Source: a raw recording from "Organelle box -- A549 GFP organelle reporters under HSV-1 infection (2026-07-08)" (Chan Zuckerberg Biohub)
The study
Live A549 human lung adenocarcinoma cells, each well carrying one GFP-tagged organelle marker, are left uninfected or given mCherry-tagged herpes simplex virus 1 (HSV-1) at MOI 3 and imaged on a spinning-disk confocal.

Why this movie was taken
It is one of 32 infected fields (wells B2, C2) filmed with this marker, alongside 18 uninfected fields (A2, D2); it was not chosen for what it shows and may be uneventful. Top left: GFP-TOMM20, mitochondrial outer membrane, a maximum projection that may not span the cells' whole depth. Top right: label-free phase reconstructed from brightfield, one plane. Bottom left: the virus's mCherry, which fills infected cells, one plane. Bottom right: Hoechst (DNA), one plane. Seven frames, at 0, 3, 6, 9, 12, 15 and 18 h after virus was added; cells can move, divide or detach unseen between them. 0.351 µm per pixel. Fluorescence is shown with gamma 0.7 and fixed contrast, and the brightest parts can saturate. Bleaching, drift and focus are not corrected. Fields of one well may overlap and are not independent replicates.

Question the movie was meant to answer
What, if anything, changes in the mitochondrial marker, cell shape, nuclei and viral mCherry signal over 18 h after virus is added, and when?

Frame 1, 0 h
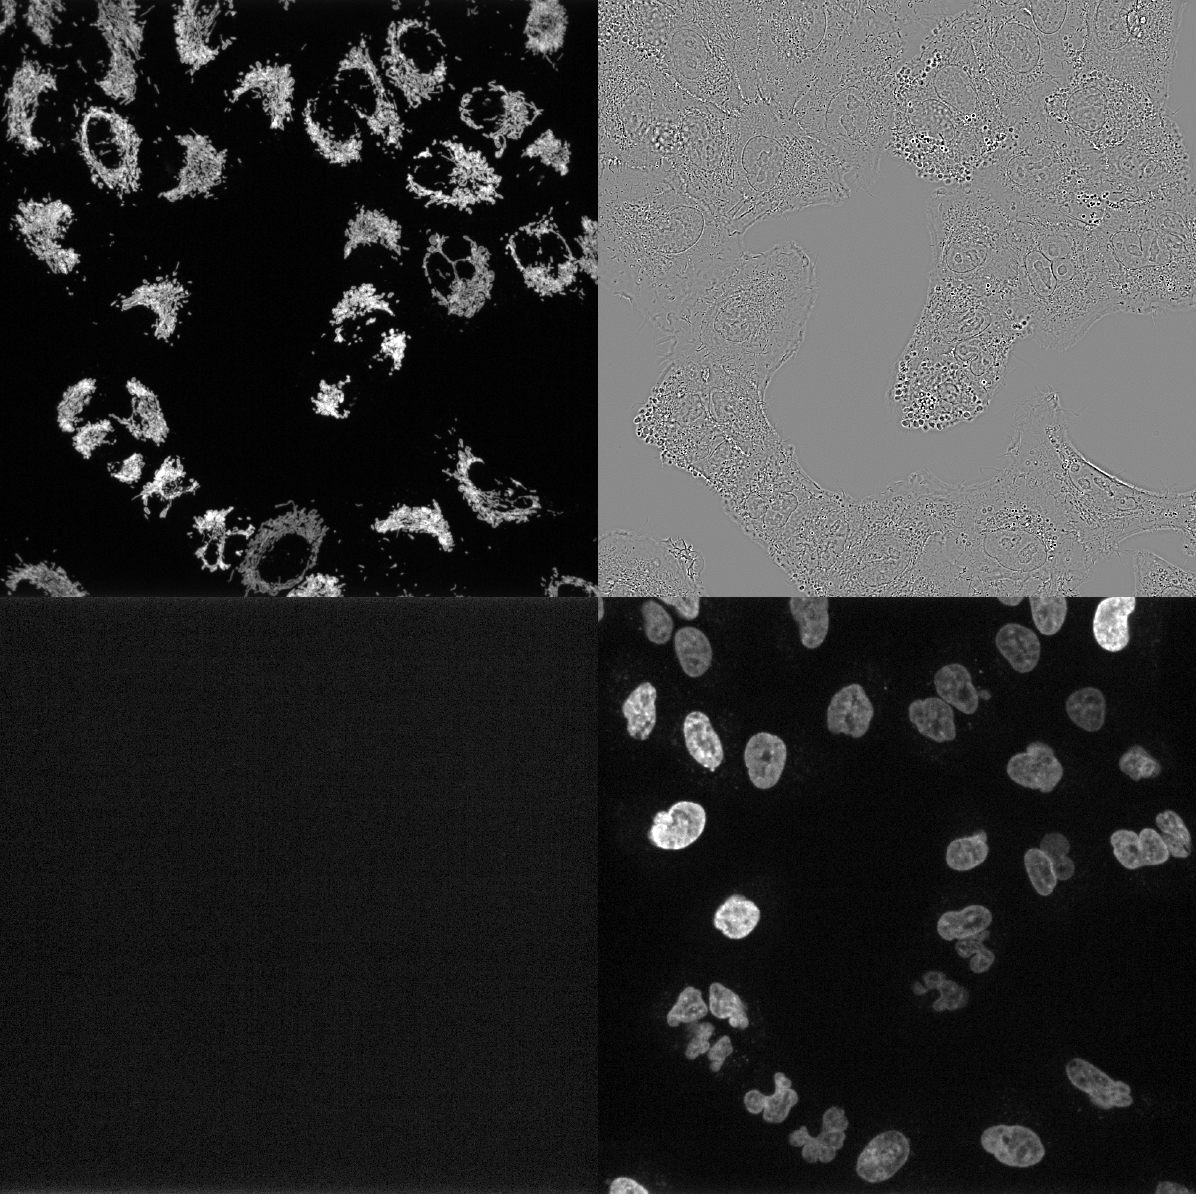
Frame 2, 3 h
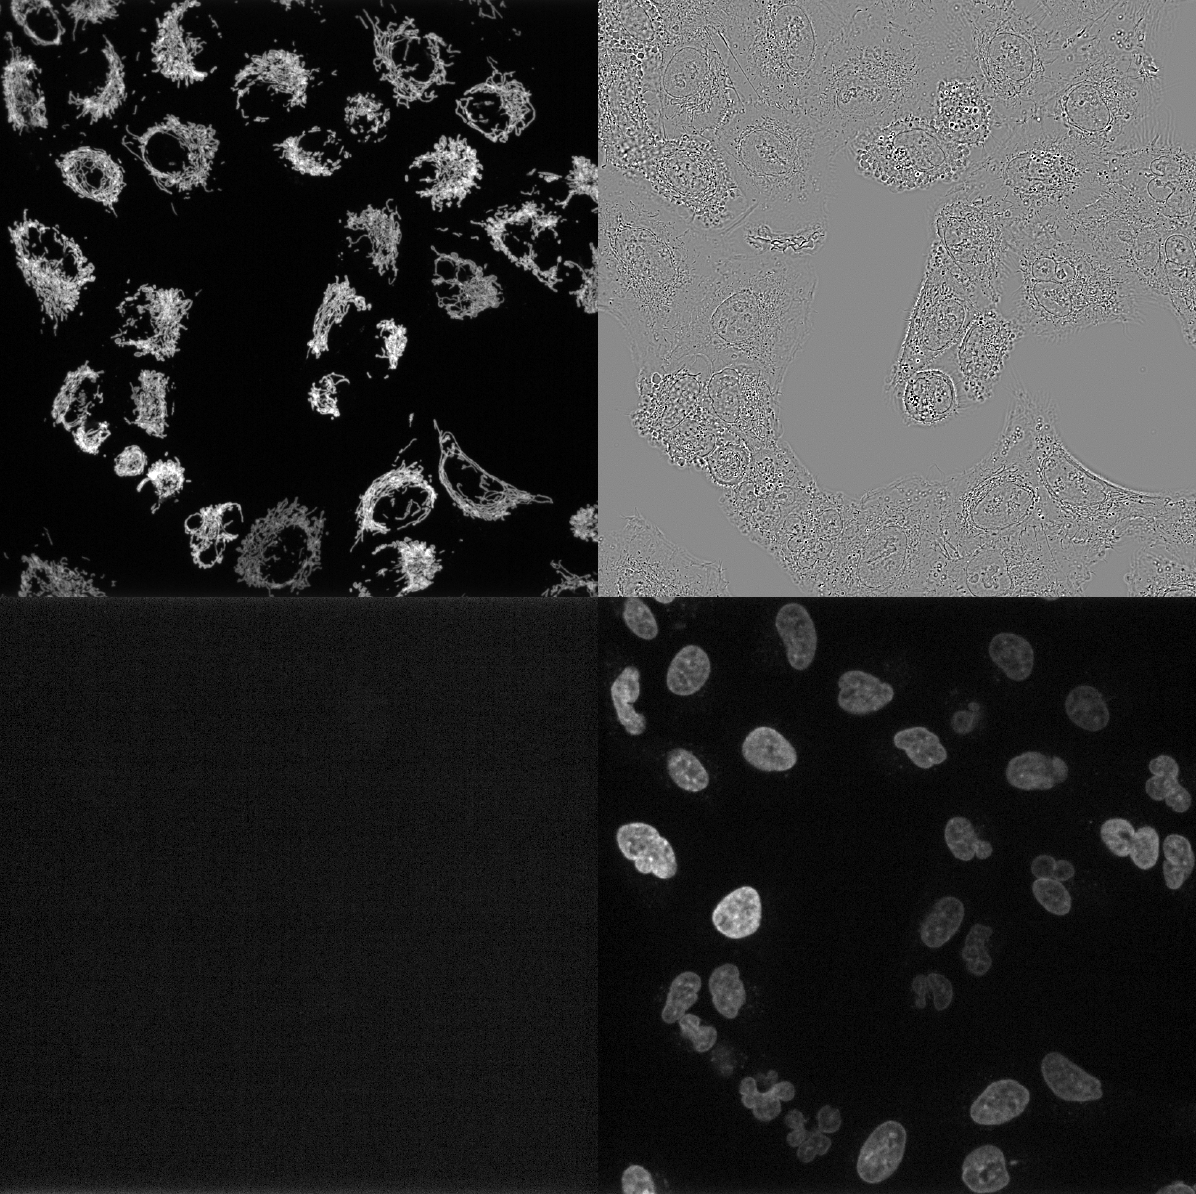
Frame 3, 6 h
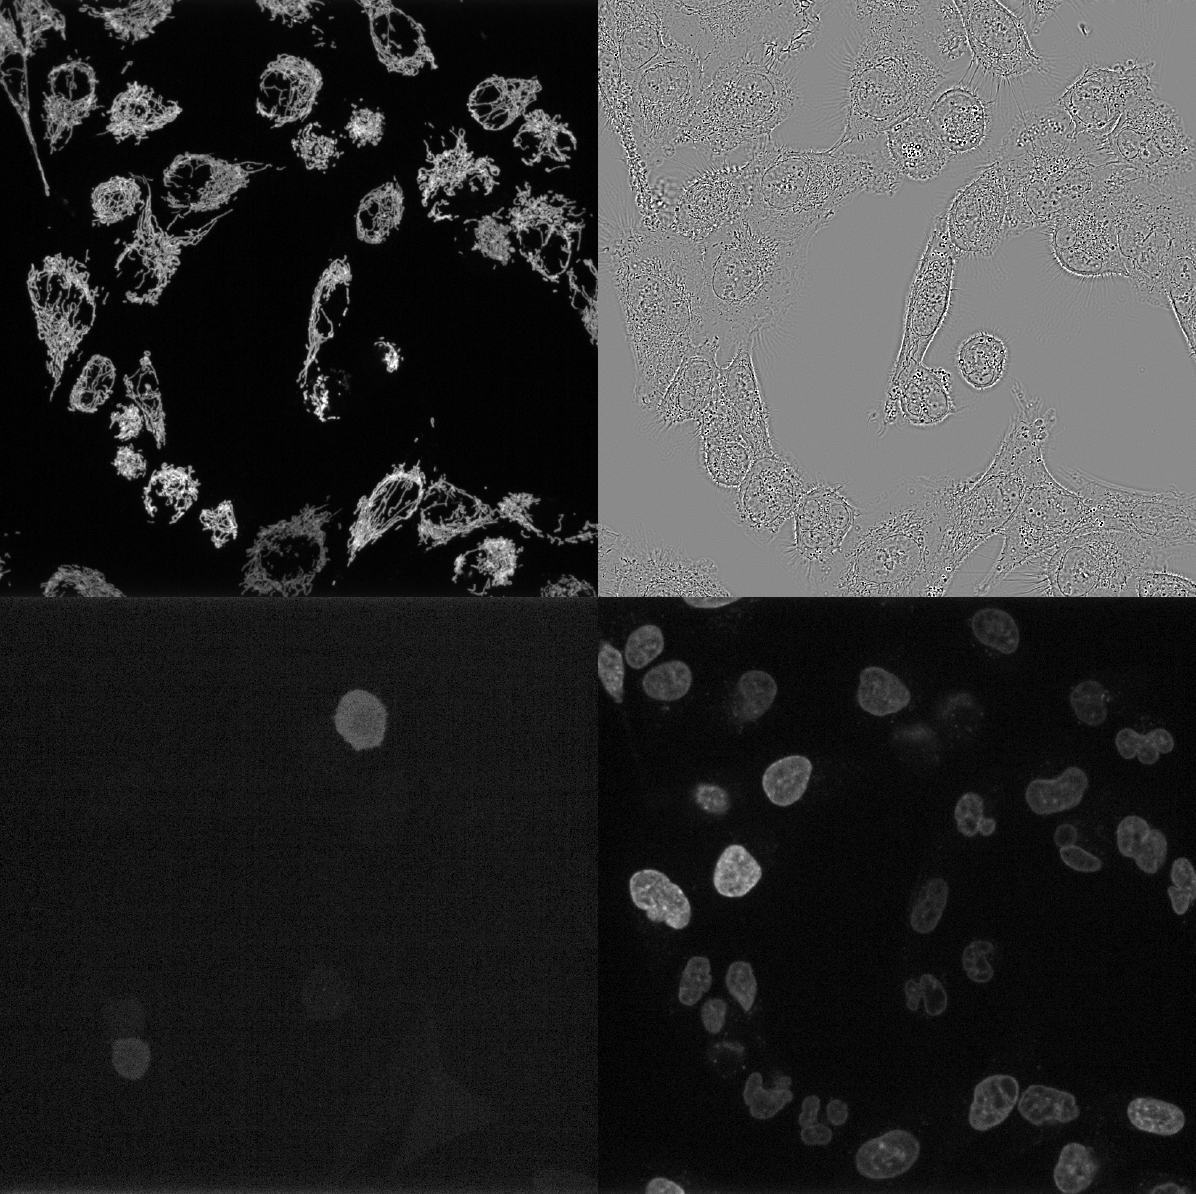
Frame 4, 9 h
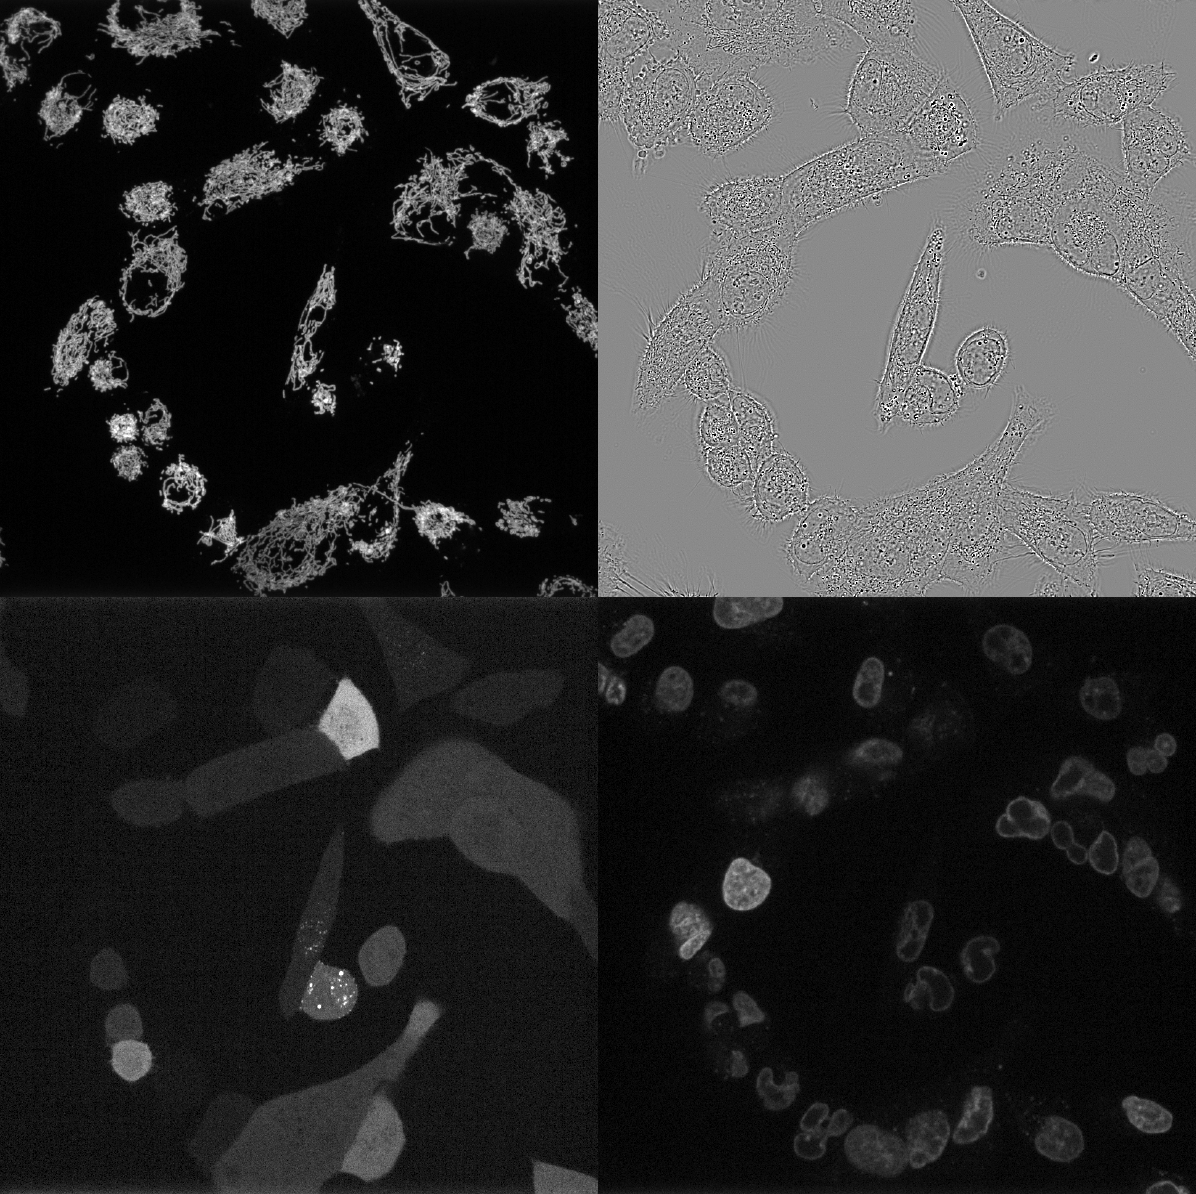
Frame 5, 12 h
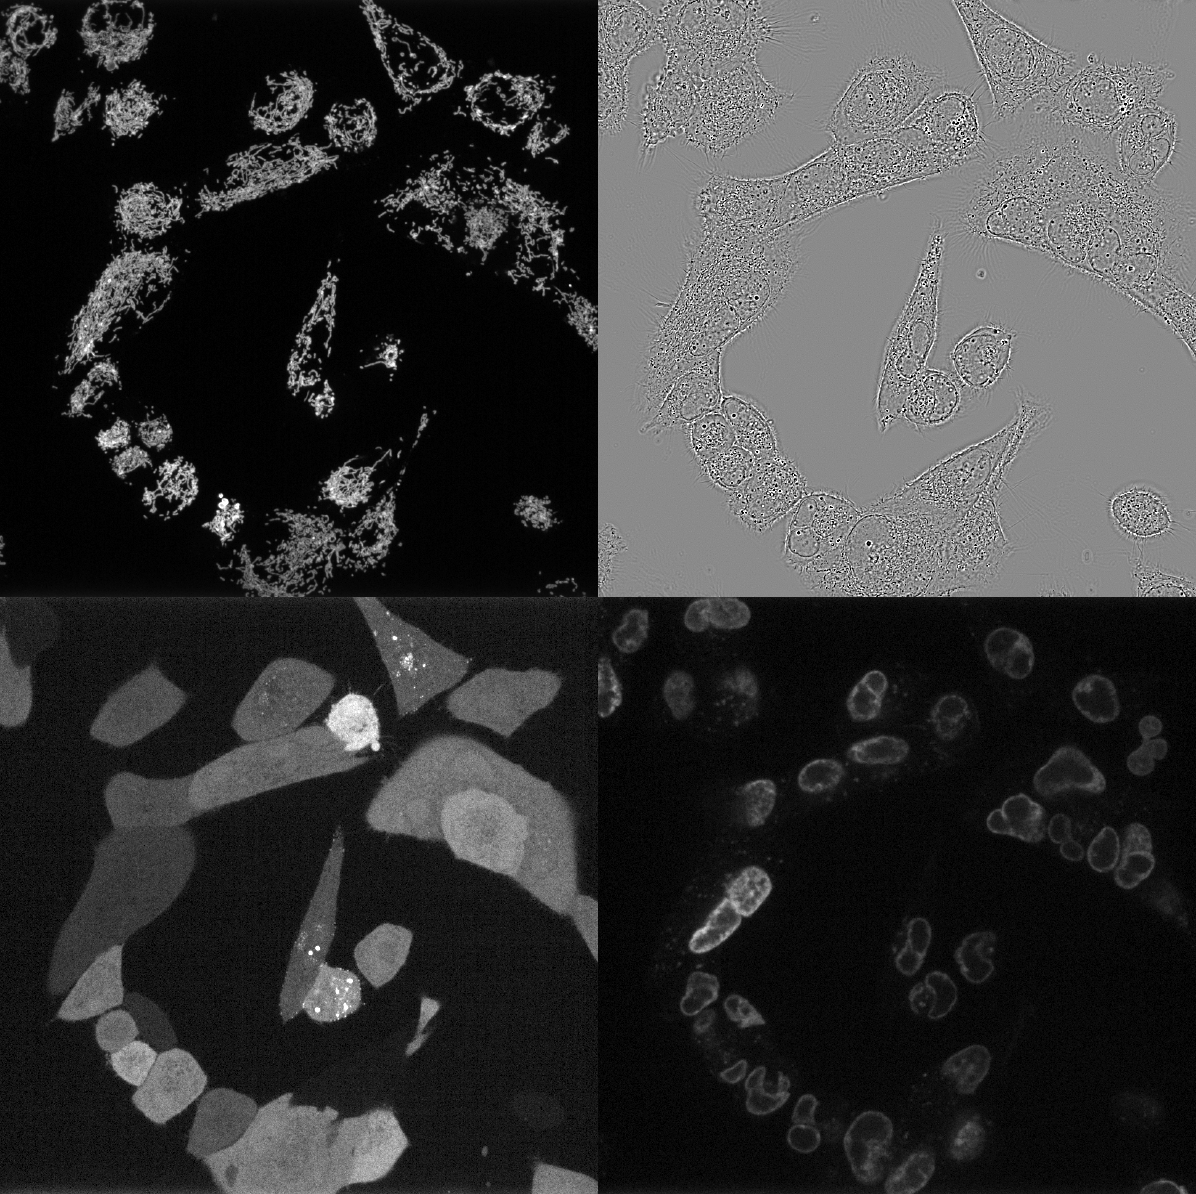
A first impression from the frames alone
Mitochondria lengthen before most cells show viral mCherry, then shorten as expression spreads. TOMM20 goes from crowded short pieces at 0 h to long tubules at 3-6 h, persisting in some cells at 9 h, then to short pieces by 12 h that last to 18 h. Per the notes, free ends per unit length fall about 30% by 6 h and regain the 0 h level by 12 h; uninfected fields do not lengthen. Other work reports either elongation or fragmentation with HSV-1; here one follows the other. The timing suggests entry, incoming virion proteins, innate sensing or inoculum starts the long phase, and that division prevails later. That cause is inference.

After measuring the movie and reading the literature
Mitochondria lengthen, then shorten during HSV-1 infection
In three filmed fields of lung cancer cells given herpes simplex virus 1, mitochondria formed longer threads by about 6 hours in most cells, before the viral marker protein was visible in nearly all of them, and were shorter again by 15 to 18 hours, while three virus-free fields showed no such swing.

The decisive tests for cause are missing: no virus-free or inactivated inoculum, no fission/fusion perturbation, and three-hour gaps that prevent firm cell tracking. What follows concerns shape and timing in three infected and three uninfected fields, two wells each.

When virus is added, these A549 cells hold their mitochondria as crowded short pieces beside the nucleus. By 6 h many carry long smooth tubules, some ringing the nucleus; later these give way to short rods and dots. Free ends per 100 px of skeleton fall from 9.96 to 6.88 by 6 h and rise to 10.36 by 15 h in the main movie; both fields of the other infected well do the same, and no control does. At 6 h, 97 of 126 infected territories lie below their field's 0 h median, against 66 of 150 uninfected. By 18 h only 31 of 115 infected territories do. At 3 h the change is partial (85 of 135) and not significant in one field.

The projection discards depth and could hide or reveal ends as cells flatten and round. Matching area and density keeps the swing; dimming or blurring the first frame does not create it. One measure disagrees about the end point: a ridge filter finds clear lengthening but only a 9-12% rebound. "Back to the starting level" is therefore method-dependent.

Lengthening precedes the reporter: 123 of 126 territories are mCherry-negative at 6 h, and 97 of those are already below the starting median. Shortening follows viral expression loosely. At 12 h mCherry-negative territories keep fewer ends than positive ones in both C2 fields (6.14 against 7.99; 4.86 against 8.10), but not in B2_11, and not in C2_7 at 15-18 h. Correlations are weak. In three of four boxed territories tubules were still at their longest with mCherry already visible.

What starts the long phase is untested, and no mock inoculum is recorded for the controls. Hyperfusion under blocked gene expression fits HSV-1 host shutoff, but that is inference.

Both halves are known. The nearest paper measures elongation in mouse fibroblasts at 8-12 h, sees it from 4 h, and cites later fragmentation from other work. Others report late elongation, late fragmentation, a smaller network at 16 h, or fragmentation from 2 h. Left as new is following both phases in the same living human fields, with the first before visible reporter: a new case of a known kind.

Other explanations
Inoculum or medium change without live virus causes the early phase (about 0.2). For: it precedes mCherry and affects most territories; no mock inoculum is documented for controls. Against: it grows to 6-9 h and controls on the same clock stay flat. Not excluded.

Cell shape or thickness changes hide or reveal ends in the projection (about 0.1 as whole cause, more as a contributor). For: cells go from crescents to rings, then round; the maximum projection discards depth. Against: area- and density-matched territories keep the swing, and long tubules then separate rods are visible in spread cells.

Well or crowding differences (about 0.05). Uninfected fields grow denser but free ends stay flat at matched density; only two wells per condition.

Bleaching, blur or display (below 0.03). Dimming or blurring frame 1 gives 9.30-10.10, not 6.88; controls dim too.

The late phase is general cell sickness or early death (about 0.3, compatible with a virus effect). For: rounding, bright blobs in a few cells. No death marker was filmed.

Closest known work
Nearest: PMC11045090 (opened), HSV-1 in MEFs. Mitochondria longer at 8 h (2.8 µm) and 12 h (2.9) than uninfected (2.0); cryo-SXT shows elongated forms from 4 h; it cites fragmentation after 18 h from other work. Same: elongation early to mid infection, fragmentation late. Differs: mouse cells, separate preparations per time, late fragmentation not measured there, and its mitochondrial counts suggested early fragmentation then fusion. Left as new: both phases in the same living human fields, with the early one scored before visible reporter.

PMC7948757 (opened): fibroblasts, TOM20; networks lengthen late (stages 3-4), attributed to RIG-I. Same marker; opposite late outcome.

PMC9262197 (opened): U2OS, elongated and branched, significant late. Opposite late outcome.

PMC8609356 (opened): THP-1, fragmentation at 18 h; cites hyperfusion in a mouse model. Matches the late phase.

PMC13585023 (opened): HEL fibroblasts, smaller network at 16 h with OPA1 cleavage and MFN2 loss. Matches the late phase; no early lengthening in passages read.

PMC6132932 (opened): HaCaT, fragmentation from 2 h. Contradicts the early phase.

PMC13336329 (opened): review of stress-induced hyperfusion, giving way to fragmentation under prolonged stress. No HSV-1 case in passages read.

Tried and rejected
- Dimming, blur and threshold choice as causes of the dip: rejected.
- Cell area and local density as causes: rejected by matching.
- Claim that lengthening is already general at 3 h: narrowed; 85/135, and not significant in C2_11.
- Claim of full return to the 0 h level: narrowed; ridge metric disagrees, 89/115 still below at 18 h.
- Tight coupling of shortening to mCherry in each cell: not established. Seen at 12 h in both C2 fields, not in B2_11, and not at 15-18 h in C2_7.
- Cut-skeleton positive control: right direction but weak, so effect sizes are not lengths.
- Searches for a live two-phase HSV-1 series: none found.

